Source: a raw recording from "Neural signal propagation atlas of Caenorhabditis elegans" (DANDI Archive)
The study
The authors stimulate single head neurons of immobilized, awake C. elegans one at a time with a cell-sized two-photon spot, while imaging calcium across the head, to measure how activity passes between neurons and compare this with the anatomical wiring.

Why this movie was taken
It is a 59 s excerpt of one of many recordings (113 wild-type-background animals, up to 40 min each, a pulse about every 30 s) collected to build the atlas; it was not chosen for what it shows. L4 larva, strain AML462, with nuclear GCaMP6s (brighter = more calcium) and the light-activated actuator GUR-3/PRDX-2 in neurons. Left: fluorescence. Right: dF/F against the first 7 s, orange up, blue down, saturating at ±100%, each frame averaged with the one before. Each frame is a maximum projection of about 25 planes, 2 volumes/s, so depth is lost. No motion or bleaching correction; movement gives paired orange and blue edges. Pulses: 7.7-8.2 s at neuron I1R (ring 83% from left, 77% from top of each panel) and 38.5-39.0 s at an unidentified neuron (27%, 19%). The ring appears 3 s before a pulse and is red during it; a flash only during a pulse may be laser artefact. Scale not recorded; the view may be rotated or mirrored.

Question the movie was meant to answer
Does calcium change in the targeted neuron or in other neurons around each pulse, and if so where, when and in which direction?

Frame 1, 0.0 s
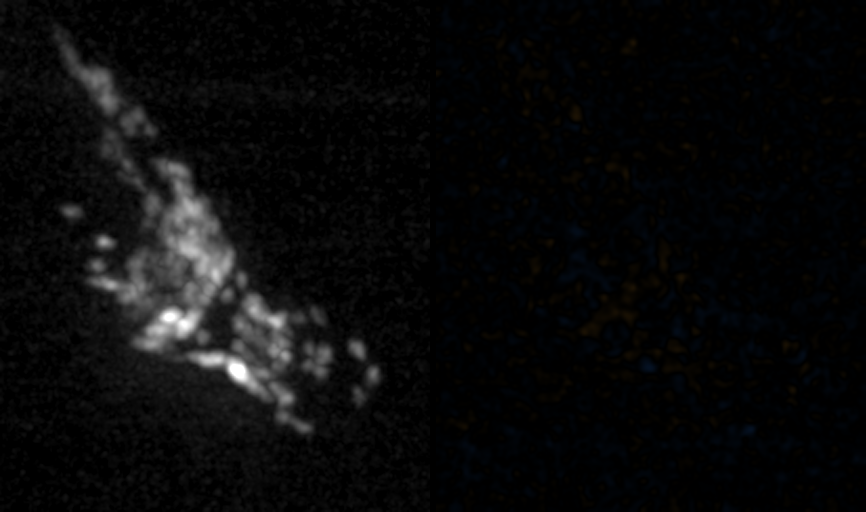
This is the head nervous system of an L4 worm, immobilized but awake: sensory neurons, interneurons and motor neurons packed into ganglia around the pharynx. GCaMP6s sits in the nuclei, so each spot is roughly one neuron's slow calcium signal, although crowded nuclei merge in projection. I1R is a pharyngeal neuron, and the I1 pair marks the front of the head neurons (PMC7081613), so its target site marks the anterior end. The sparse nuclei there are probably pharyngeal. The crowded group behind them has too many cells to be pharyngeal alone and is probably mostly anterior ganglion. The large dense mass beyond the gap would be the ganglia behind the nerve ring, and the tapering chain probably the retrovesicular ganglion and ventral cord.

Most C. elegans neurons signal with graded potentials, through chemical synapses, gap junctions and extrasynaptic neuropeptides. GUR-3/PRDX-2 lets the two-photon spot excite one cell, so its calcium should rise first, and any followers reveal functional coupling. In the known wiring, only the RIP pair joins the pharyngeal neurons to the rest of the nervous system (PMC8989417), a narrow bridge for any signal leaving I1R.

No pulse has been given yet. The uneven nuclear brightness reflects expression, depth and overlap as well as calcium, so the brightest cells are not necessarily the most active. The dF/F map shows only faint, scattered departures from baseline with no nucleus clearly changing, which is expected because this moment belongs to the reference period.

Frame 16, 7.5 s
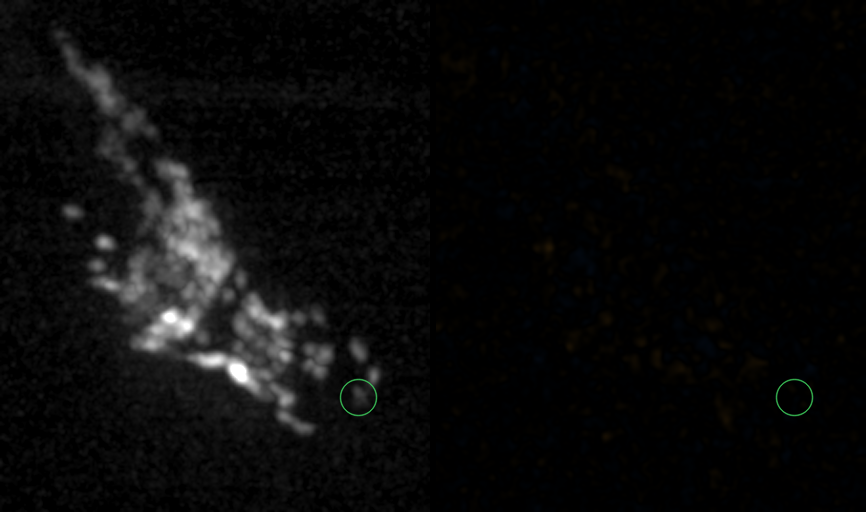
The network is at rest: over these 7.5 s no neuron shows a sustained calcium rise or fall, and the nuclei keep nearly the same relative brightness. The dF/F map holds only faint specks that differ from one moment to the next, without the paired edges that movement would leave, so the head is also still. In other recordings, immobilized worms switch spontaneously between whole-network activity states over tens of seconds. No such switch is evident here, although slow drift would be partly hidden because the baseline comes from this same period.

I1R, now marked as the target, is a dim nucleus with no clear departure from baseline. Its pulse has not begun, so this is its pre-stimulus level. Dimness alone does not show that I1R is inactive, since expression and depth also set it, but a quiet target in a quiet network should make a sizeable evoked response easy to recognise.

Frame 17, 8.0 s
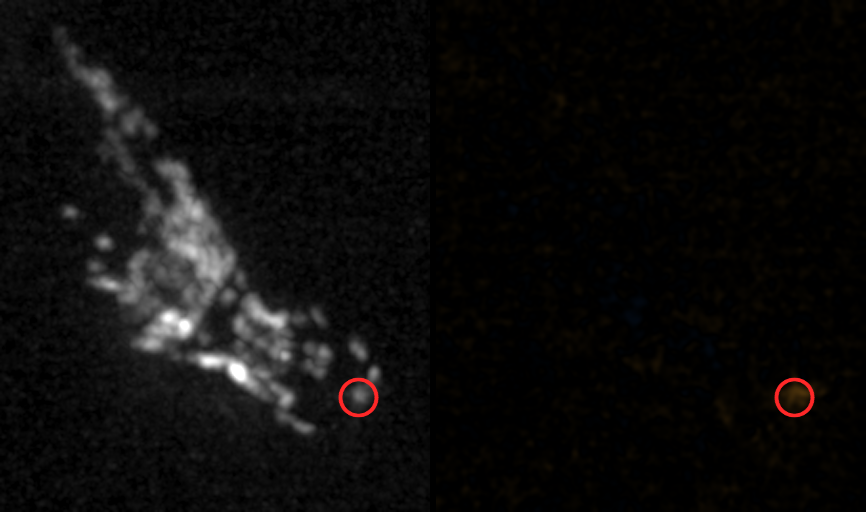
The two-photon pulse is now on I1R, and the flash at this neuron is more probably laser light than a calcium response. Its nucleus more than doubles in brightness within a single volume, and the glow spreads well beyond the nuclear outline into tissue with no labelled cell. Calcium sensed by a nuclear reporter should stay within the nucleus and build more slowly. The dF/F map shows only a modest increase, partly because each map frame is averaged with the one before.

Underneath this glow, the light may be acting through PRDX-2 and GUR-3 to depolarize I1R and let calcium in through voltage-gated channels, but nothing at this moment can separate the two. A signal that persists or grows after the laser stops would favour calcium.

The neighbouring nuclei at the front of the head and the ganglia around the nerve ring show no clear change beyond the earlier flicker. One volume into the pulse is too early to rule out slower, weaker coupled responses.

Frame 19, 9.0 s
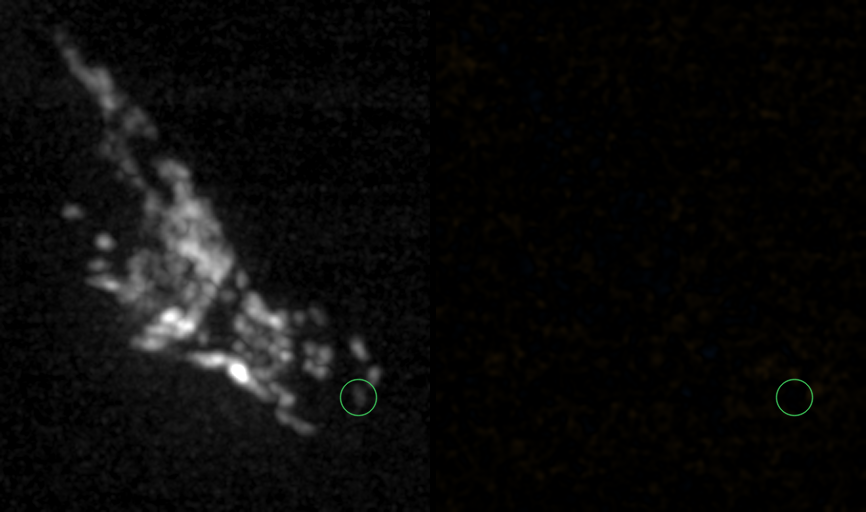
I1R shows no calcium rise that outlasts its pulse so far. Its nucleus fell back to its dim resting level within half a second of the laser stopping, and by 9.0 s the dF/F map is empty at the target. The lingering dF/F signal at 8.5 s is explained by averaging with the preceding pulse frame. GCaMP6s typically takes a second or more to decay, and nuclear calcium usually lags the cell body, so such an abrupt loss fits laser light better than calcium.

This does not show that I1R was untouched. The light may have depolarized it too weakly to raise nuclear calcium detectably, or the GUR-3/PRDX-2 response may still be building. One dim nucleus in the small four-cell cluster nearest I1R is slightly raised, but a single volume is not enough to call it a response. The nerve-ring ganglia stay near baseline, so no clear downstream response is visible about one second after the pulse.

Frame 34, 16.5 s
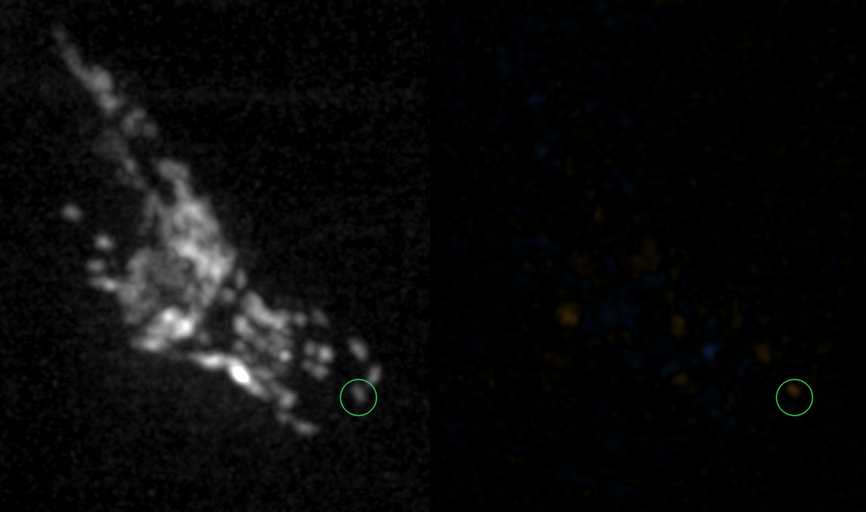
I1R now shows a calcium rise that began well after its pulse. Its nucleus leaves baseline at about 11-11.5 s and stands roughly 40-50% above it from 14 s, without a paired dark edge that would suggest movement. With the laser off for seconds, stray light cannot explain this. GUR-3/PRDX-2 signalling probably built up slowly, with the nuclear sensor lagging further. In another animal of the same dataset, two targeted neurons also flashed during the pulse and then rose seconds later, which favours an evoked response, though a spontaneous rise remains possible.

A dim nucleus in the four-cell cluster nearest I1R moves first: it rises by about 40% from 9.0 to 11.5 s, then falls most of the way back. It precedes I1R's own visible rise, so it is either an early follower of a depolarization too small to see in I1R's nucleus, or spontaneous.

Elsewhere, a nucleus in the anterior ganglion dims steadily, by about 30% at 16.5 s. Its decline had begun by 6-7 s, before the pulse, so it is not inhibition through I1R. From 15 s a spot also brightens at the edge of the main ganglionic mass farther from I1R, perhaps a late follower or spontaneous activity. No network-wide switch is visible.

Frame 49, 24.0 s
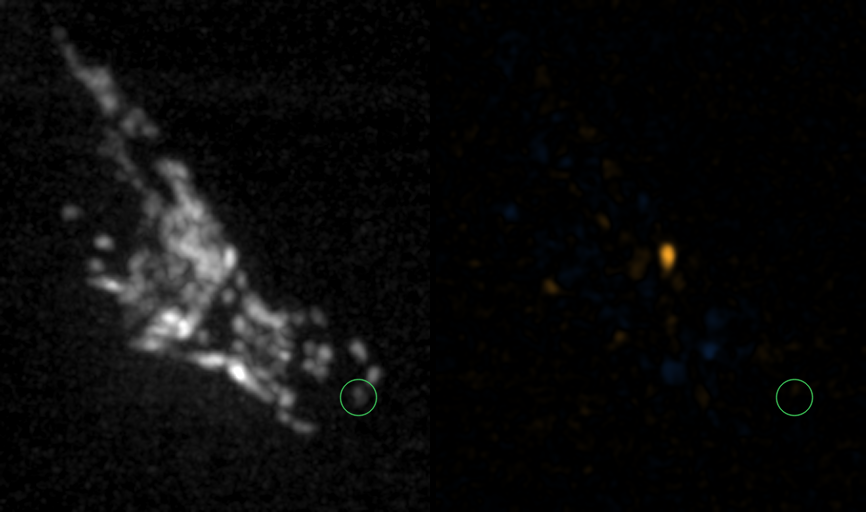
One neuron at the edge of the main ganglionic mass, on the side facing the anterior ganglion, has switched into a higher-calcium state. Its nucleus starts to rise at 17.5 s, about doubles by 20 s, and then holds near that level to 24.0 s. With no matching dark edge, calcium entry explains this better than movement. The ups and downs between volumes are no larger, in proportion, than this nucleus's resting scatter, so they fit one sustained depolarization and do not show separate bouts.

I1R is still near the top of its own rise when this neuron switches on, and only afterwards fades, reaching baseline at about 24 s. The new activity therefore starts about 10 s after the pulse and 6 s after I1R's calcium began to climb. That order allows slow peptide signalling or an indirect route, but it continues unchanged as I1R declines, and a spontaneous switch would look the same.

The nucleus that dimmed earlier falls further, to about 40% below baseline, and a neighbour has now lost about 15%. The very bright nucleus nearby begins to darken at one side. The spot noted at 16.5 s has faded by 20.0 s, so it was brief.

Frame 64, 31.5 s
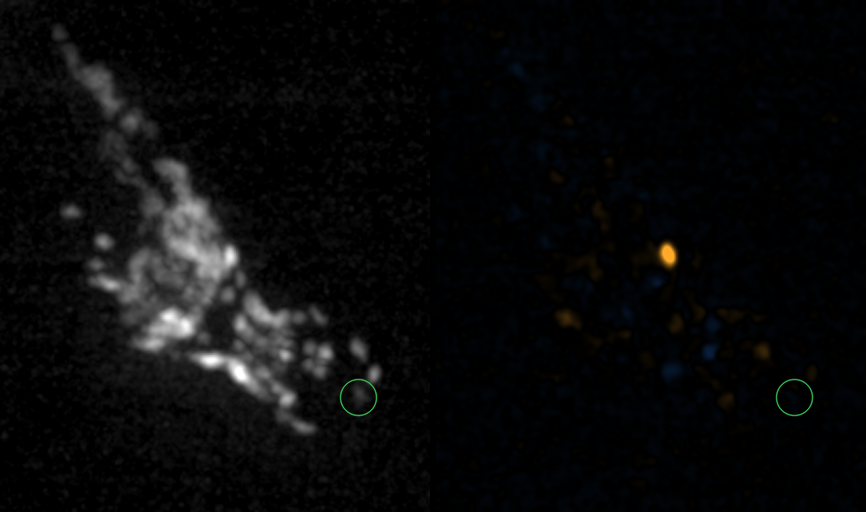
The active neuron at the edge of the main ganglionic mass climbs to a second, higher calcium level. Its nuclear signal stays about 100% above baseline to 27 s, then rises from 28 s to nearly 200% at 30.0-31.5 s. A second step fits stronger or more frequent depolarization added to the first, with calcium entering faster than it is cleared. Its immediate neighbours do not follow clearly, so this is not a network-wide switch.

I1R is at baseline throughout, so ongoing I1R calcium activity is not driving this second step. That strengthens a spontaneous reading, although a lasting peptide effect cannot be excluded.

Three anterior-ganglion nuclei are now dim: the first has levelled off about 40% below baseline, the second has lost about a quarter, and the very bright one has begun to fall. They do not shift sideways and many neighbours keep their brightness, so a slow calcium decrease is more likely than bleaching, though a change in depth could contribute. In the four-cell cluster near I1R, one nucleus has held about 25% above baseline since about 15 s, outlasting I1R's own rise. It could be a slow follower or ongoing activity. The second pulse will therefore meet a network already containing an active neuron.

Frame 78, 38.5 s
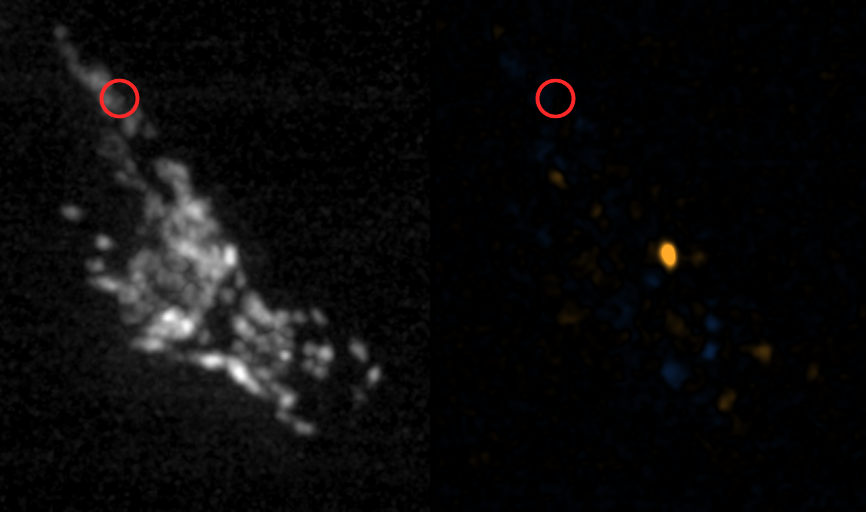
The active neuron at the edge of the main ganglionic mass holds its calcium high and is still gaining slowly. The dF/F map has reached its ceiling and looks steady from 31.5 to 38.5 s, but the nucleus itself continues from about 190% to above 200% over baseline. This fits sustained depolarization or bouts too closely spaced for calcium to clear. I1R stays at baseline, and the anterior-ganglion nuclei remain low, with the very bright one still falling.

The second pulse has just begun, on a neuron in the tapering chain, probably the retrovesicular ganglion or ventral cord. This target was near baseline beforehand and shows no clear rise, nor the flash seen at I1R. One volume, averaged with the one before, is too early to call a failure, especially since I1R's own rise came seconds late.

A small nucleus between the target and the main mass has risen on its own during this interval, from about 31 s, and is now roughly 70% above its dim resting level. It was active before the laser, so its present signal cannot be a response to this pulse.

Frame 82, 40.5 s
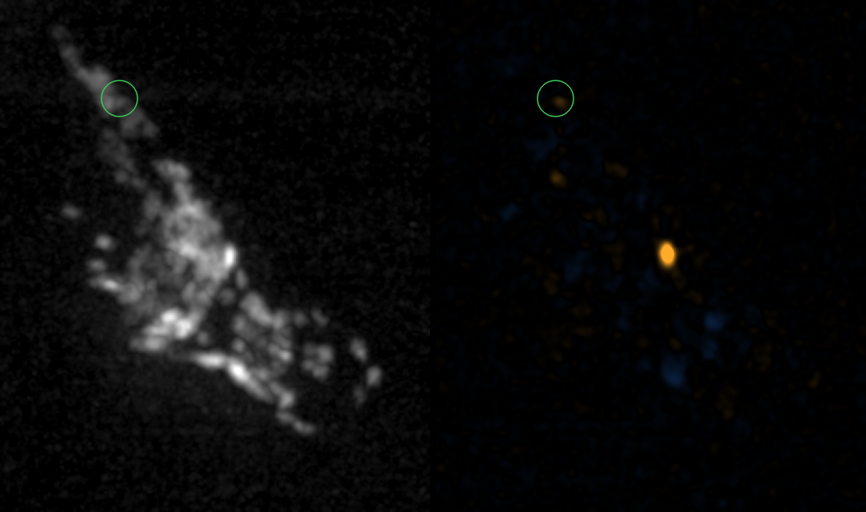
The second target now shows a small signal rise that outlasts its pulse. It appears by 39.0 s, late in the pulse, and averages about half above baseline through 40.5 s, about 1.5 s after the laser stops. Stray light could add to the first volume but cannot explain the persistence, so weak calcium entry after GUR-3/PRDX-2 activation is plausible. Unlike I1R, this neuron does not flash brightly and fall back to rest, and its rise began without a delay of seconds. The rise is small, however, and neighbouring nuclei in the chain change shape slightly, so a small tissue shift could contribute.

No follower appears yet. The chain neighbours stay at baseline. A faint signal at the near end of the main ganglionic mass comes from a nucleus that was already slightly raised before the pulse. An isolated nucleus beside that mass dims, and the weak rise in the four-cell cluster near I1R drops for a moment. These scattered changes are within what those nuclei do at rest, through spontaneous activity or slight displacement in depth. The active neuron at the edge of the main mass stays high, so the pulse has not visibly interrupted its ongoing activity.

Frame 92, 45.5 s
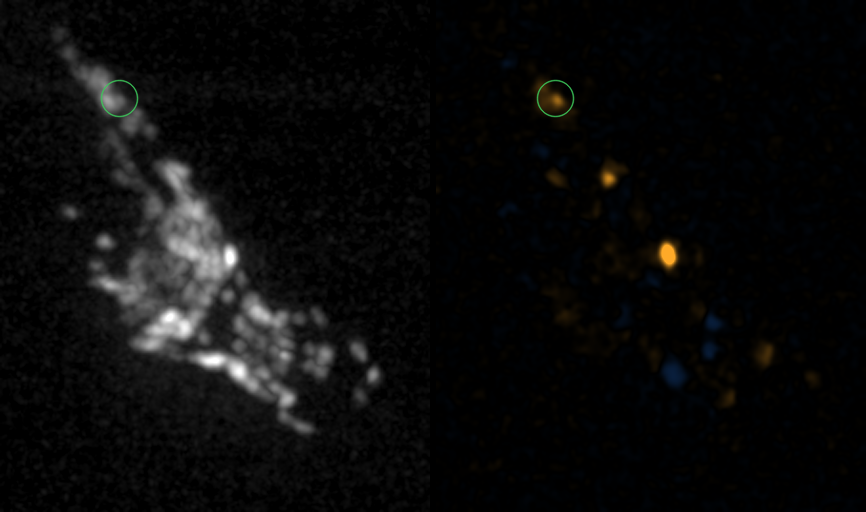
The second target's calcium now steps up clearly. It keeps its small early rise, about a third above baseline, to 41.5 s, then climbs within one second to more than twice baseline by 42.5 s, about 3.5 s after the laser stopped, and holds there through 45.5 s. Slow GUR-3/PRDX-2 signalling with gradual calcium entry probably explains this late step, as at I1R, although here a small response preceded it. The brighter nucleus that touches the target also rises from 42.5 s, to about 50% by 45.5 s. It may be the first coupled neighbour, though overlap with the target's own light adds to it.

A neuron at the near end of the main ganglionic mass climbs as well. It leaves baseline at 41.0 s, about 2 s after the target's first rise, steepens from 43.5 s and is well over twice baseline at 45.5 s. That order, with the target first, makes it the best candidate follower, but one trial cannot separate coupling from a spontaneous rise. The weak rise in the four-cell cluster near I1R returns; because it also occurred before this pulse, it is probably ongoing activity. The strongly active neuron stays high, and the dimmed nuclei stay low.

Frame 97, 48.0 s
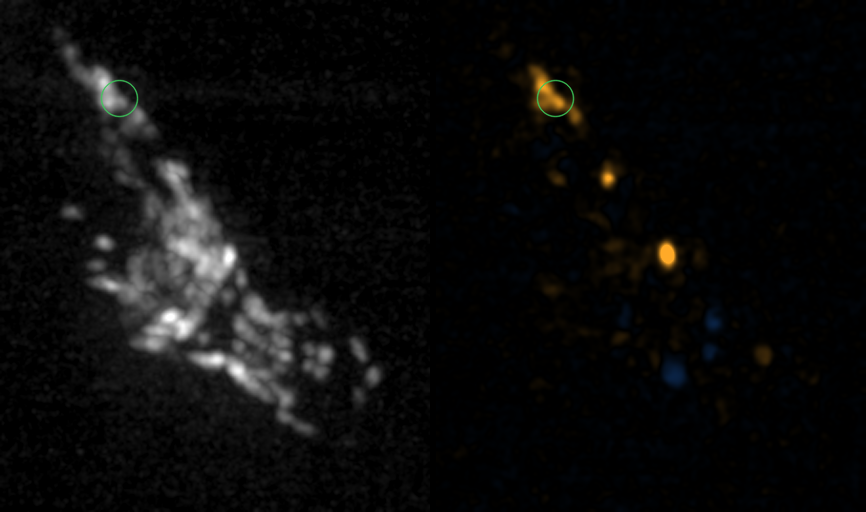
Calcium activity is no longer confined to the second target: several neurons of the tapering chain now rise with it. The target keeps brightening, to about three times its baseline. The nuclei on either side of it join together at 45.5-46.5 s, one toward the main mass and one away from it, and both have about doubled by 48.0 s, about 9 s after the laser stopped. The raw fluorescence rises too and no matching dark edge appears, so calcium entry explains this better than a tissue shift, although a shift in depth remains possible.

If these are ventral cord motor neurons, gap junctions or shared premotor input could recruit them together. In other work, the A-type motor neurons oscillate on their own and receive mixed gap-junction and chemical drive from AVA (PMC5780044). The order, target first and both sides about 3-4 s after its main step, suits spread from it, but a spontaneous motor-circuit event would look similar.

The candidate follower at the near end of the main mass levels off after 46.5 s while the chain is still climbing, so it does not track the chain closely. The strongly active neuron is unchanged, and the weak rise near I1R partly fades.

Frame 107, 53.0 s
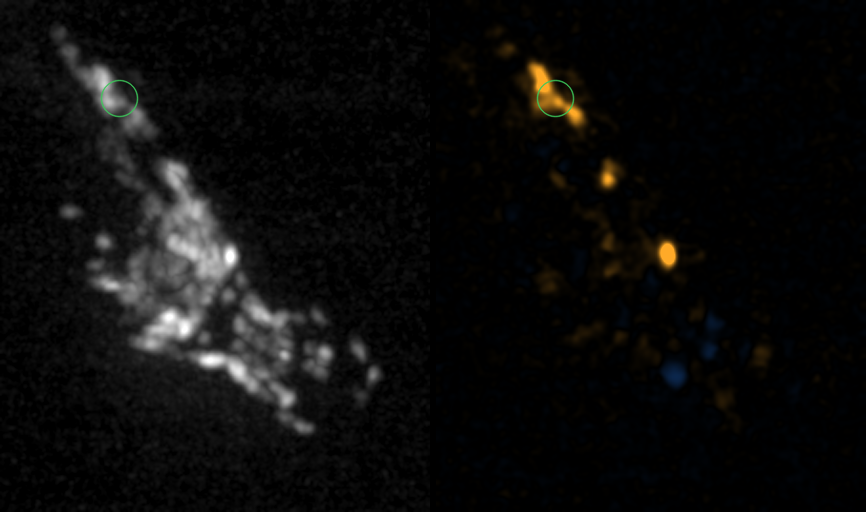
The neurons of the tapering chain stay active together, and the target's neighbours have caught up with it. Signal in the target and its two neighbours stalls or dips at 49.0-49.5 s and recovers from 50.0 s. By 53.0 s, about 14 s after the laser stopped, both neighbours exceed their 48.0 s levels, at roughly 160-170% above baseline, while the target only holds its own, near 200%. The neighbour on the side away from the main mass adds the most fluorescence because it was brighter at rest; relative to baseline no neighbour has overtaken the target.

Such prolonged, shared activity suggests that gap junctions or common premotor input sustain the group. The pulse may have triggered it, but passive spread from the target alone explains it less well now that the neighbours climb while the target does not. A spontaneous motor-circuit event remains possible. The brief shared dip is weak evidence for coupling, because these nuclei already flickered together at rest, as a slight shift in depth would make them do.

The candidate follower at the near end of the main mass stays high through the dip, further weakening its link to the chain. The strongly active neuron remains near the map's ceiling and the anterior-ganglion nuclei stay low, so no network-wide switch is evident.

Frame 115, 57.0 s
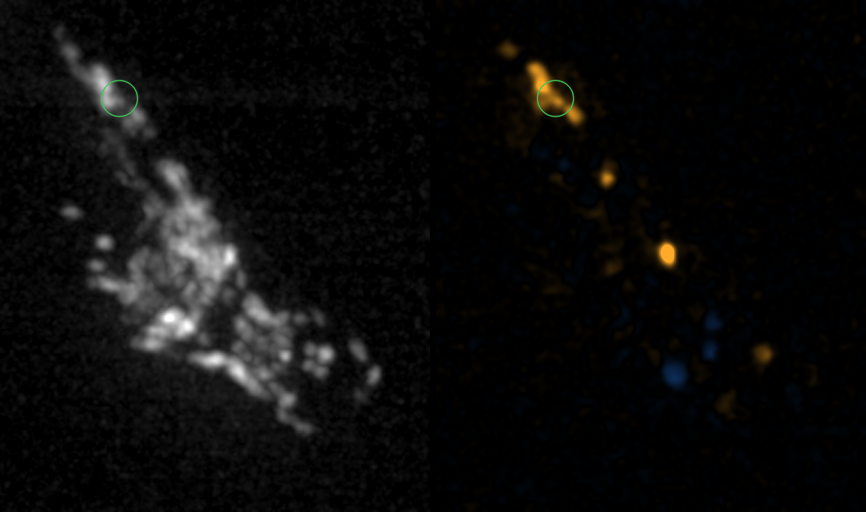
The chain neurons keep their calcium raised together to 57.0 s, about 18 s after the second laser pulse ended. The target and its two neighbours fluctuate without a lasting fall up to 56.5 s, all between about two and a half and three times baseline, and drop together in the last volume, which is too little to call a decline. Farther along the chain, away from the main mass, another nucleus that was only moderately raised at 53.0 s approaches twice its baseline by 57.0 s. Gap junctions or shared premotor input could be recruiting it, but this does not show that the pulse started the group's activity.

The candidate follower near the main mass weakens slightly while the chain stays active. This separation further argues against tight coupling, although a brief response to the pulse remains possible.

Near I1R, one nucleus of the four-cell cluster strengthens further while I1R itself stays slightly below baseline, so this is probably ongoing activity. The strongly active neuron remains near the map's ceiling; its raw signal looks lower at 57.0 s, but a neighbouring bright nucleus dims too, so a small depth shift is possible.

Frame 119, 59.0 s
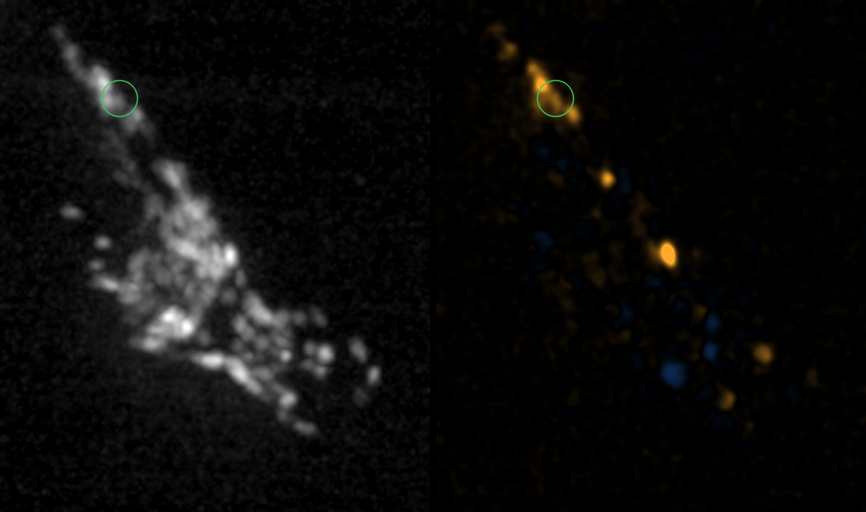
The chain neurons are beginning to lose calcium signal, about 20 s after the second pulse. The target and its two neighbours step down together from 57.0 s and do not recover by 59.0 s: the target loses about a third of its rise and the neighbours somewhat less, though all remain more than twice baseline. Meanwhile the nucleus recruited earlier, farther out along the chain, keeps climbing to about twice baseline, and a weak rise appears beyond it. Activity may be passing along coupled motor neurons, but a slight shift is also possible: faint dark edges now accompany several signals, including the candidate follower's.

A nucleus in the anterior ganglion, at the end of a row of elongated nuclei, stands about 50% above baseline from 57.5 s, and one nucleus of the four-cell cluster near I1R reaches about 70%. I1R does not rise with them, so its calcium is probably not driving them. The strongly active neuron stays near the map's ceiling and recovers in raw signal by 57.5 s, so its 57.0 s dip was only a fluctuation.

Overall, both targets show increases after their pulses, each with a main rise several seconds late. The chain response is the best candidate for evoked group activity, but one trial cannot separate it from spontaneous activity.

